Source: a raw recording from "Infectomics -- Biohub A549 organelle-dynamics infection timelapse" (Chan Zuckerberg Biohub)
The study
Live A549 human lung adenocarcinoma cells carrying a fluorescent organelle reporter are imaged in 3D over time on Mantis, a combined label-free and light-sheet microscope, either uninfected or infected with Zika or dengue virus. The fields listed for this marker are uninfected or dengue-infected (MOI 5).

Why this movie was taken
It is one of 12 uninfected control fields (wells B1 and B4), for comparison with infected wells; this one is from B1, with no virus or vehicle added. Fields of one well may overlap. Top panel: fluorescence, green = TOMM20 (mitochondria). A viral sensor (magenta) is listed, but this well shows only background there, so its cells appear to lack it. Bottom panel: label-free phase of the same field, one plane. 33 frames, 28.3 min apart, from 3.5 to 18.58 h after the plate's other wells were infected; 0.178 µm per pixel. Fluorescence is a projection that may not span the full cell depth, shown at gamma 0.7 with fixed contrast; the brightest parts can saturate. Bleaching, drift and focus are uncorrected. The field was not chosen for what it shows and may be uneventful.

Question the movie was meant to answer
What do the mitochondria and the cells do over about 15 h without infection, and does anything change?

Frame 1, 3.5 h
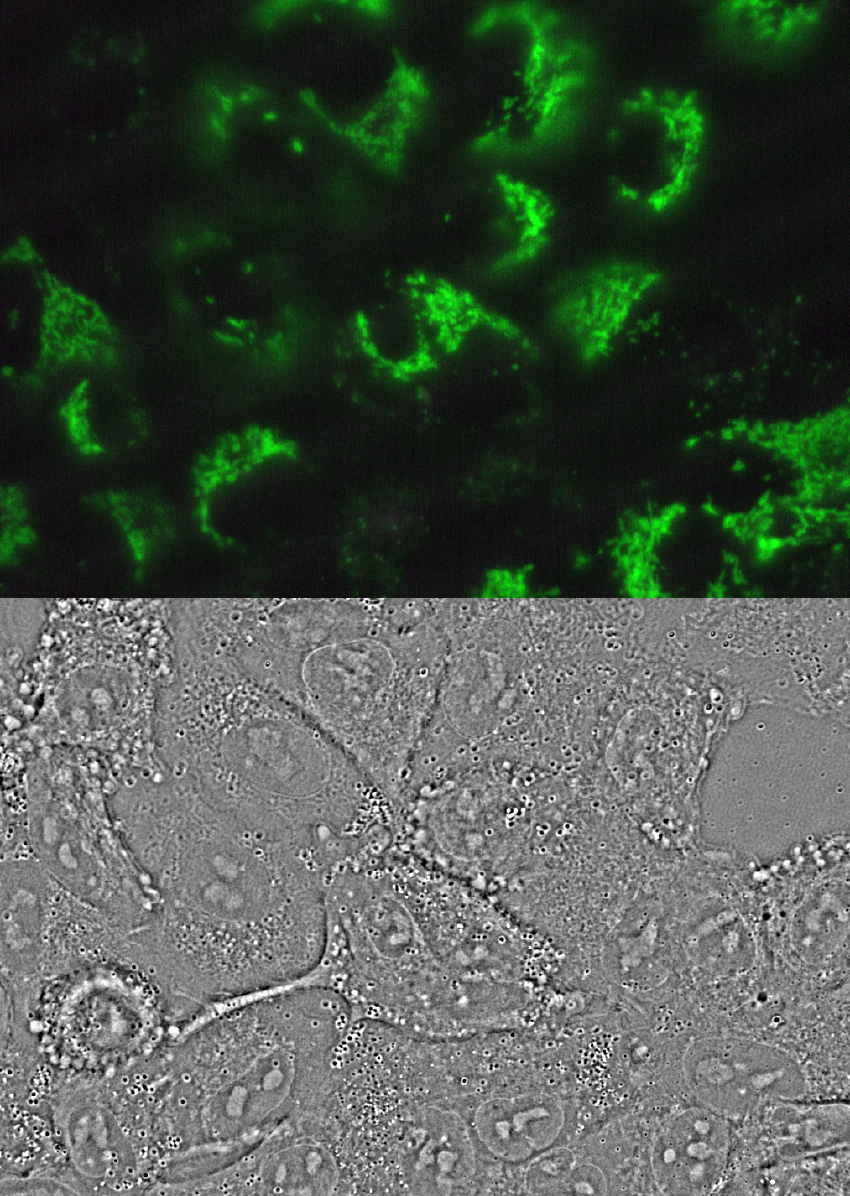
These A549 cells form a nearly confluent epithelial-like sheet, and their mitochondria carry a fluorescent tag on TOMM20, a receptor of the outer-membrane complex that admits most nuclear-encoded mitochondrial proteins. The tag therefore reports where mitochondria lie and what shape they take, not their membrane potential or ATP output. In cells generally, fusion and fission remodel this network while motors move it, mostly along microtubules. Dengue can alter mitochondrial shape, so these virus-free cells show how much change comes from growth, migration, division and imaging alone.

At the start, most cells look like healthy interphase cells: phase shows intact nuclear outlines with prominent nucleoli, and the cytoplasm holds many small, refractile granules, probably lipid droplets and other vesicles. Mitochondria gather beside the nucleus, often as a crescent around one side, and the close-up resolves short rods and tangled threads with a few separate dots toward the periphery. This perinuclear clustering probably follows the microtubule-organizing centre. Some cells show little TOMM20 signal, from uneven reporter expression or mitochondria outside the imaged depth. The sheet is not static in design: one open gap remains, and a compact, raised cell with a visible nucleus is joined by a long, thin process to a central cell cluster. No cell is clearly in mitosis.

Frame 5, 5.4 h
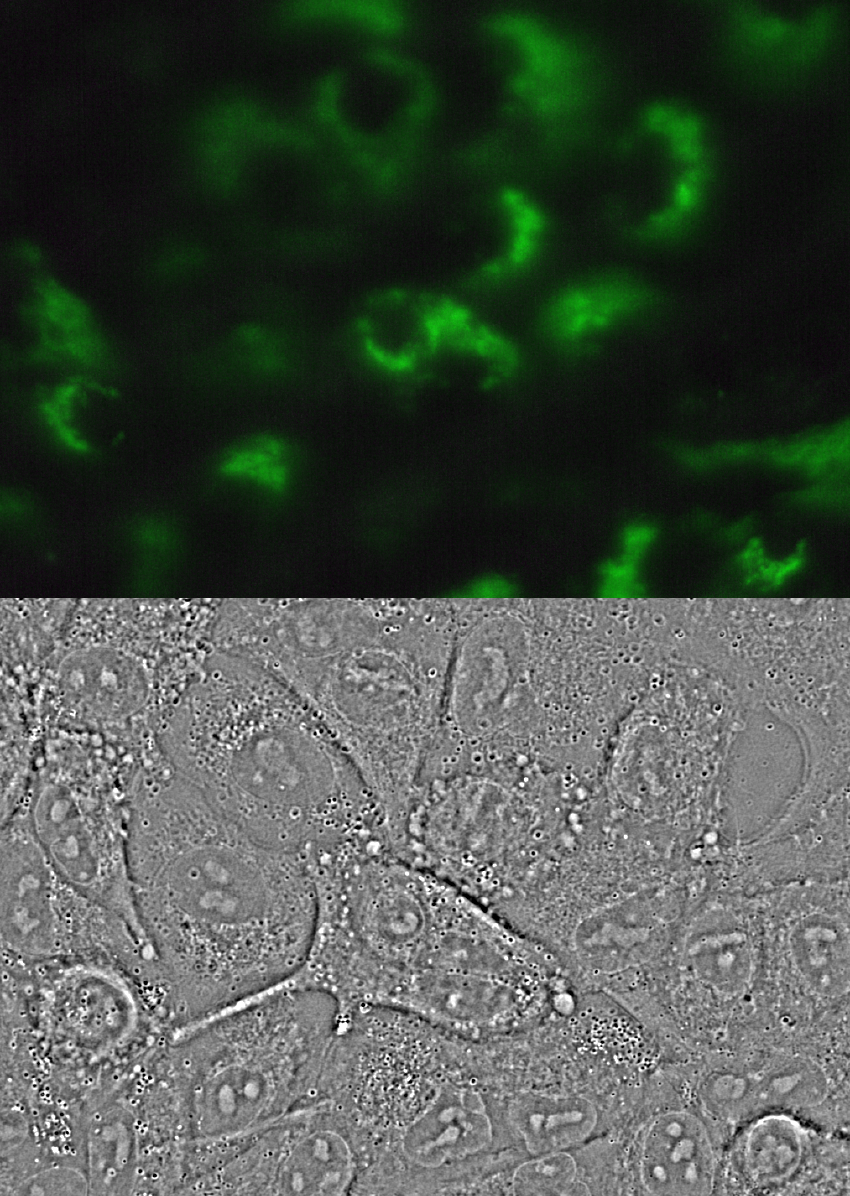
The sheet is closing its open gap: the neighbouring cell on the outer side spreads a thin, curved lamella into the bare area, which shrinks in every frame to about 13 µm wide and 24 µm long. Actin-driven lamellipodial protrusion is the probable engine, as in other epithelia that meet a free edge, and no death or division is needed to explain it.

Until 4.9 h the mitochondria stay perinuclear but keep rearranging. One crescent extends into a nearly complete ring around its nucleus, and single long tubules reach out and shift within half an hour, probably along microtubules. They show neither wholesale fragmentation nor collapse.

The sudden smoothing of TOMM20 at 5.4 h is a focus shift, not mitochondrial swelling or loss. The compact cell keeps sharper mitochondria, as does a second cell near the lower edge that has just become raised and bright-rimmed, so the focal plane probably sits higher. This newly compact cell still shows a nuclear outline, so it could be retracting or preparing for mitosis.

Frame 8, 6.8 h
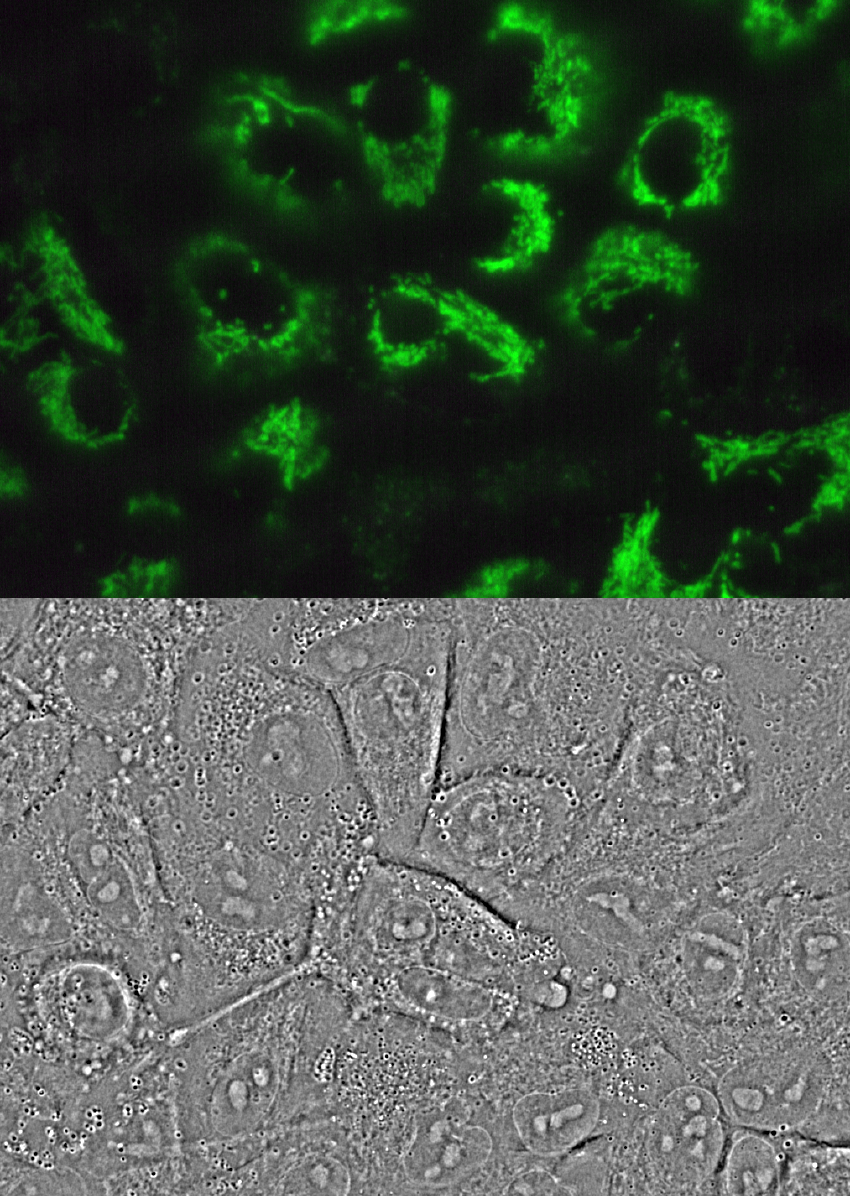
The sheet has finished sealing its gap: the lamella and the cell facing it keep narrowing the bare patch through 6.3 h, and by 6.8 h continuous cytoplasm covers it. The compact cell near the lower edge flattens again, its bright rim fading while it keeps a single nucleus with nucleoli, so its earlier rounding was a passing retraction, not mitosis. The other compact cell stays raised and intact.

TOMM20 resolves rods and threads again from 5.9 h, confirming that the smoothing was optical. Mitochondria then redistribute with cell shape. In the upper cell, a ring around the nucleus becomes a mass packed toward the narrowing end as the cell turns into a wedge with straight borders, probably under actomyosin tension. The cell beside the former gap instead extends its crescent into a nearly closed ring. Motors on microtubules and the cytoplasm left by the nucleus probably set both patterns. Rings newly visible in dim cells may only reflect imaged depth.

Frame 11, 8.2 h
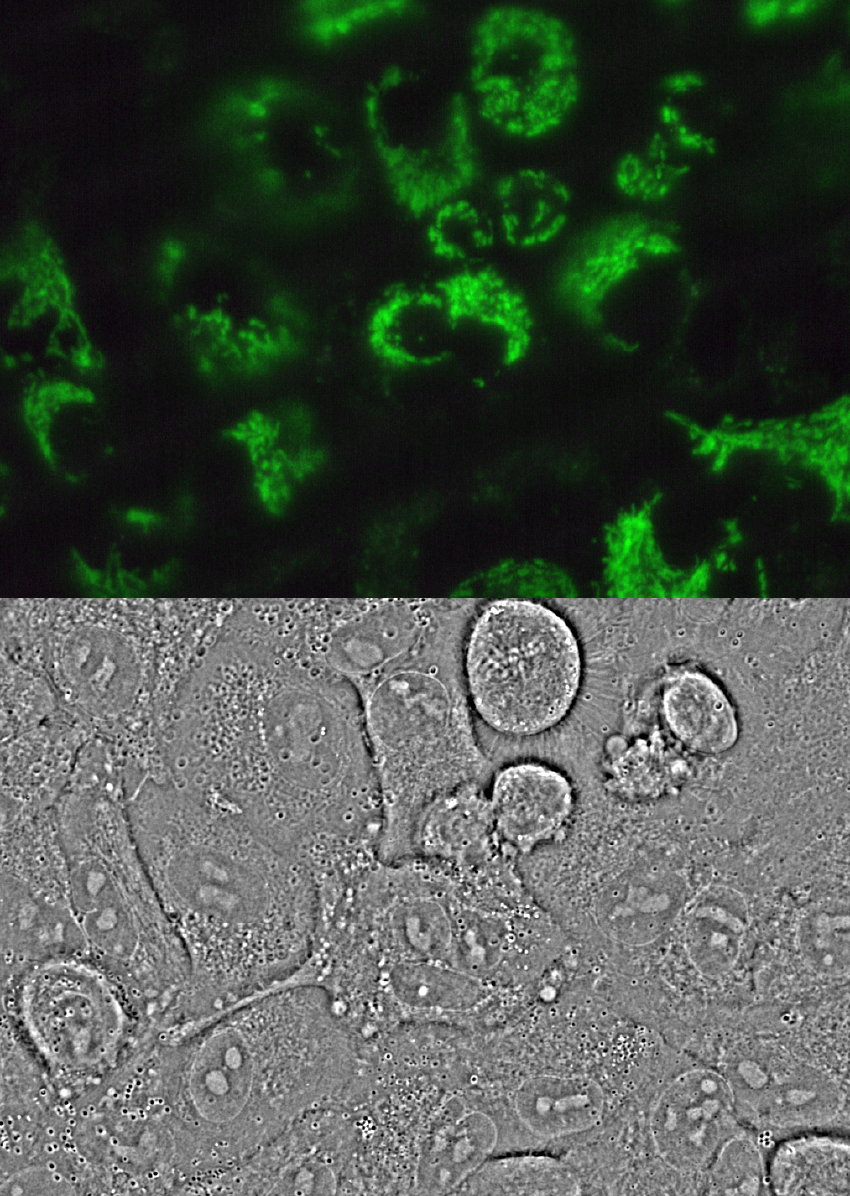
Several cells enter mitosis, and two appear to have divided by 8.2 h. The ringed cell in the upper sheet rounds by 7.3 h, and the cell with the compact crescent by 7.7 h. Each then becomes two touching bodies, both containing TOMM20. One body of each pair is still round and bright-rimmed while its partner is lower and blebbed, so the daughters are probably respreading unequally. Apoptotic blebbing is less likely given the paired mitochondria, but later respreading would settle it.

The first cell keeps its mitochondrial ring while rounding at 7.3 h; by 7.7 h both rounded cells hold short, separate rods spread through the cell. Their connected mitochondrial stretches shorten from roughly 7 to 3 µm on average, although crowding in the crescents makes the starting length uncertain. In other mammalian cells, CDK1-cyclin B phosphorylates the fission protein Drp1 and promotes its recruitment to mitochondria at mitosis [PMC8595210], helping both daughters inherit them; that probably applies here.

A third, larger cell rounds by 8.2 h, leaving radiating retraction fibres that probably anchor it. A fourth domes up at the lower edge at 7.7 h and is already lower by 8.2 h, but too little of it is in the field to call a division. The adjacent wedge-shaped cell broadens as its neighbours round, while flat interphase cells keep clustered mitochondria. Fragmentation here therefore accompanies normal division without virus.

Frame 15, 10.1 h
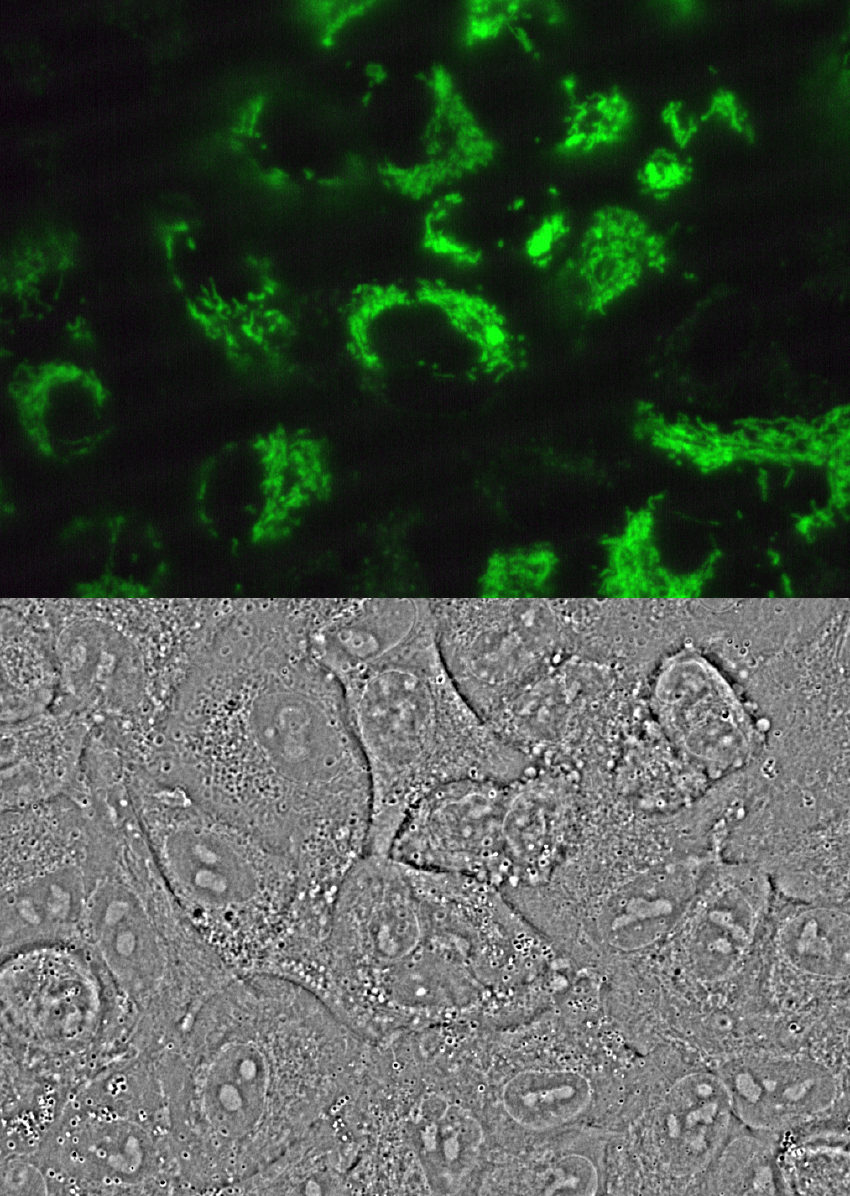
Most of the dividing cells are leaving mitosis and rejoining the sheet. The large rounded cell splits between 8.2 and 8.7 h into two blebbing daughters, each carrying TOMM20-labelled mitochondria, and both flatten from 9.2 h. The central pair is low with nuclear outlines by 10.1 h. This recovery confirms division in these two pairs and argues against apoptosis; the blebs probably reflected cortical contractility during cytokinesis and re-adhesion.

The outer pair looks abnormal. From 9.6 h its larger, still raised body contains two nuclear outlines side by side with mitochondria between them, while no nucleus is visible in the blebbed partner. The cleavage furrow probably slipped to one side of both chromosome sets, leaving one binucleate cell and a body of cytoplasm with mitochondria; a nucleus hidden by the blebs cannot be excluded.

Mitochondria in the central daughters first ring the cell, then gather by 9.2 h into compact clusters on the sides facing away from each other. Dynein-driven transport along rebuilt microtubules is the likely cause. The clusters' brightness probably reflects crowding rather than new TOMM20, and crowding also hides whether the fragments have fused.

As the daughters spread, the wedge-shaped neighbour tapers again. Its mitochondria shift to one side of the nucleus, probably following cell shape. The central cluster withdraws its long process, while the compact cell at the other end of the sheet stays raised.

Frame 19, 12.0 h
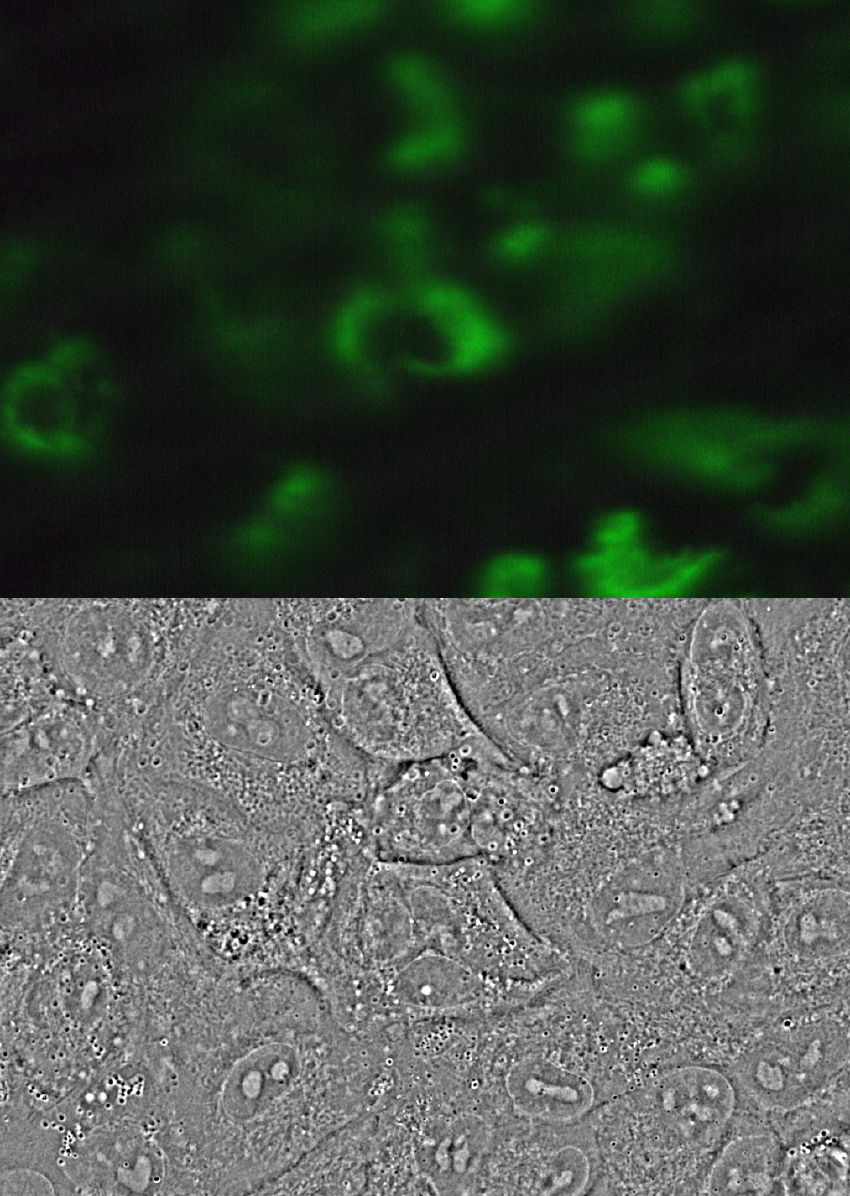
Most daughters are re-establishing interphase layout, but the outer pair is not a normal pair. In the central pair, the tight mitochondrial clusters loosen by 11.5 h into partial arcs beside each nucleus, probably as motors spread them along interphase microtubules. The larger outer body flattens and elongates from 10.6 h and still holds two nuclei within one outline, with mitochondria between them and arching around one. Its blebbed partner shrinks, keeps compact mitochondria and shows no nucleus. One binucleate daughter and one without a nucleus is the likeliest reading; a dying daughter with an obscured nucleus remains possible.

The wedge-shaped cell holds its tapered tail until about 11.0 h, then withdraws it and becomes broader. Loss of tail adhesion under actomyosin tension would explain this, and the central pair moves into the vacated space. The compact cell that had been raised since the start flattens by 10.6 h with one visible nucleus and keeps its mitochondrial ring, so its long rounding was reversible and was not followed by division.

TOMM20 blurring at 12.0 h is loss of focus, not mitochondrial change.

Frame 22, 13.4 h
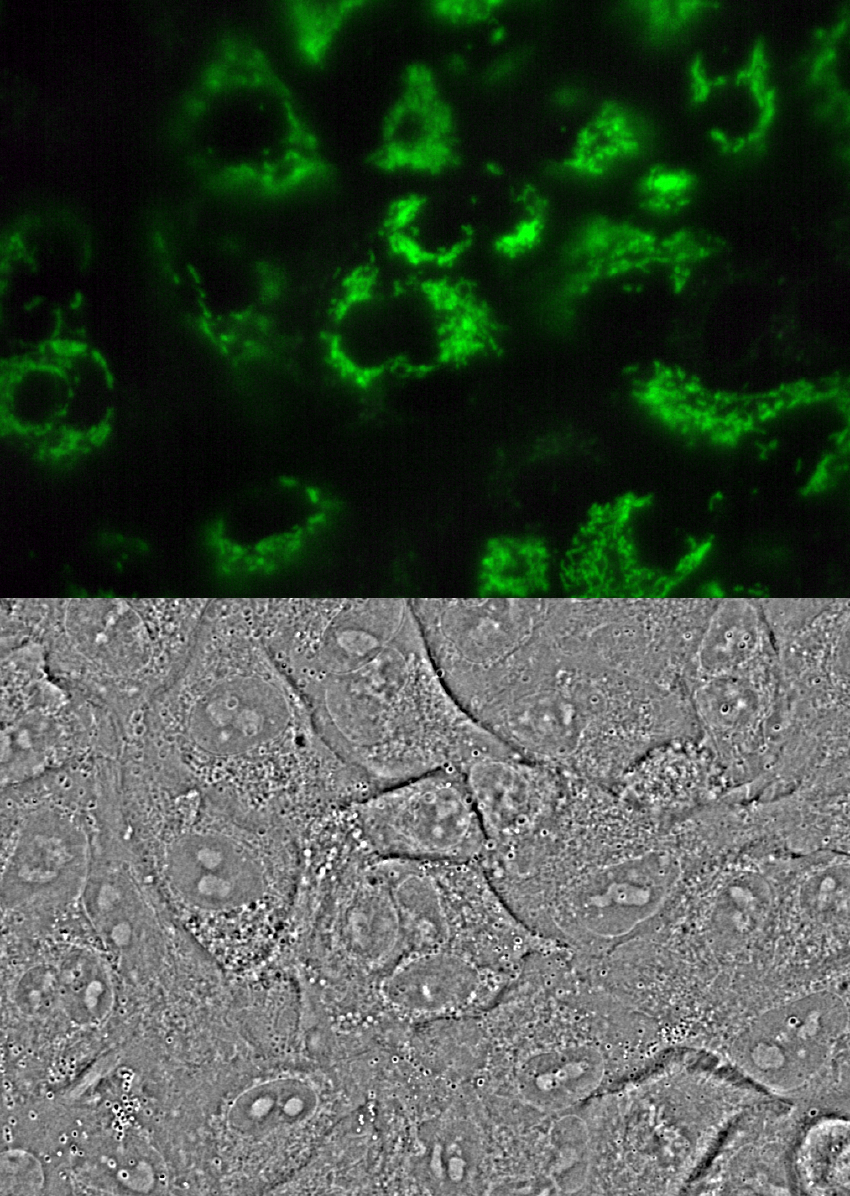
Near the lower edge, a flat cell very probably enters mitosis. Its nuclear outline and nucleoli fade by 12.9 h; by 13.4 h no envelope is visible, dense clumps, probably condensed chromosomes, lie mid-cell, and the margins become thick and raised. Its mitochondria loosen from a dense crescent into a meshwork of rods and threads. Actomyosin contraction at mitotic entry would explain the margins, although the cell is far less rounded than the earlier dividing cells.

The blebbed partner in the outer pair loses its prominent blebs after 12.9 h and is lower and broader by 13.4 h, with granular cytoplasm. Its mitochondria remain compact and still no nucleus shows, whereas the larger partner's two nuclei, each with nucleoli, are now distinct. Settling of a nucleus-free body fits better than delayed respreading of a normal daughter.

The central daughters share a sharp, straight border from 12.5 h, probably a cortex under tension with new cell-cell adhesion. The left daughter's mitochondria extend along the underside of its nucleus toward that border by 13.4 h, while its sister's stay mostly on the far side. Individual rods and threads show the mitochondria were intact through the focus loss. The flattened, formerly compact cell now shows two nuclei, both bordered by TOMM20, so it is binucleate or overlapped by a neighbour.

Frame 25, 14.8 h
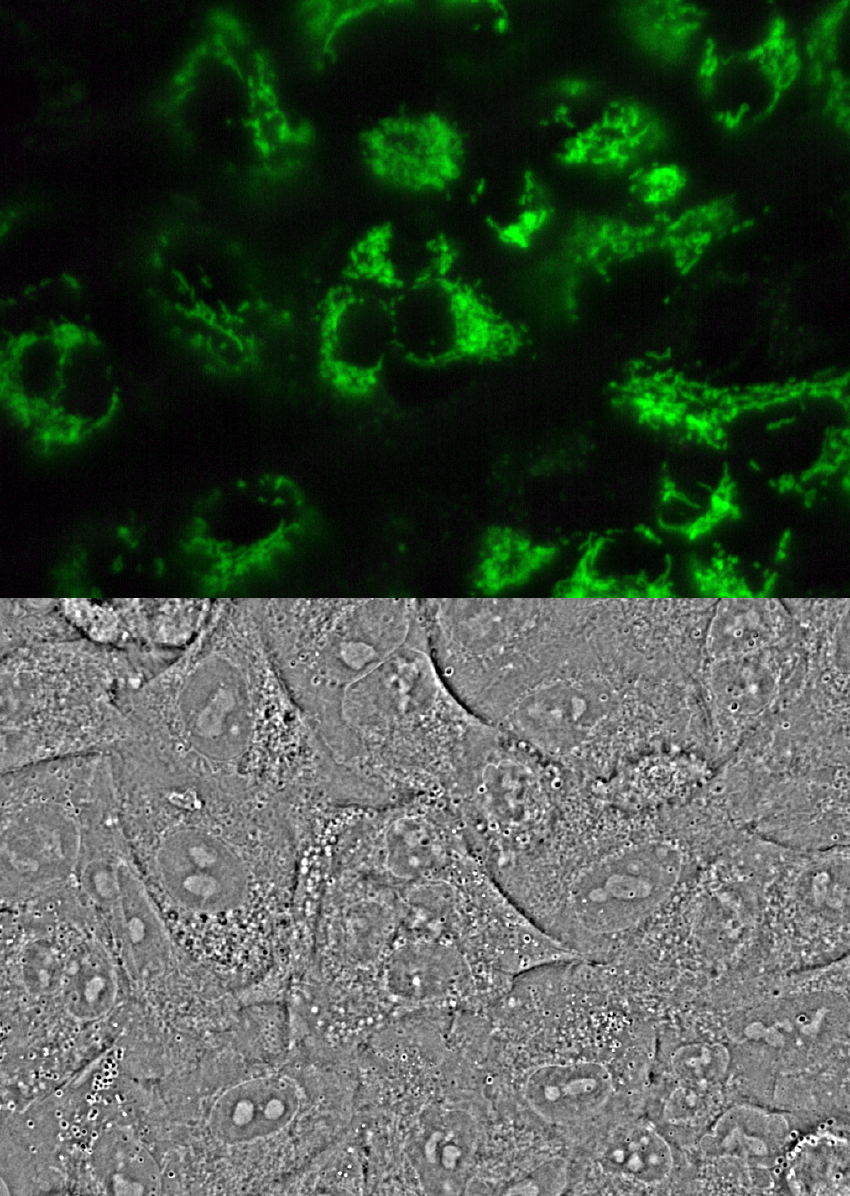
The lower-edge cell completes a division. By 13.9 h the thick margins are gone and a thin, dark boundary separates two groups of mitochondria; by 14.3 h a new nucleus with several small, round nucleoli stands on each side, each encircled by TOMM20-labelled threads. The mitochondria formed long loops around the new nuclei within half an hour of division, unlike the short rods of the earlier rounded cells, so fragmentation was milder or was reversed quickly by fusion; the frame interval cannot separate these. One new nucleus looks two-lobed at 14.8 h, common just after envelope reassembly.

At the upper edge, another cell rounds by 14.3 h and has two rounded lobes by 14.8 h, suggesting cytokinesis, though the field cuts it off.

The central daughters lose their sharp shared border as they spread, probably as cortical tension falls. The left daughter's mitochondria now flank its nucleus; its sister's remain compact. In one upper cell, mitochondria and granules shift together to one side of the nucleus, suggesting shared microtubule-based positioning.

The outer pair's small partner stays raised and granular without a nucleus, beside its binucleate sister.

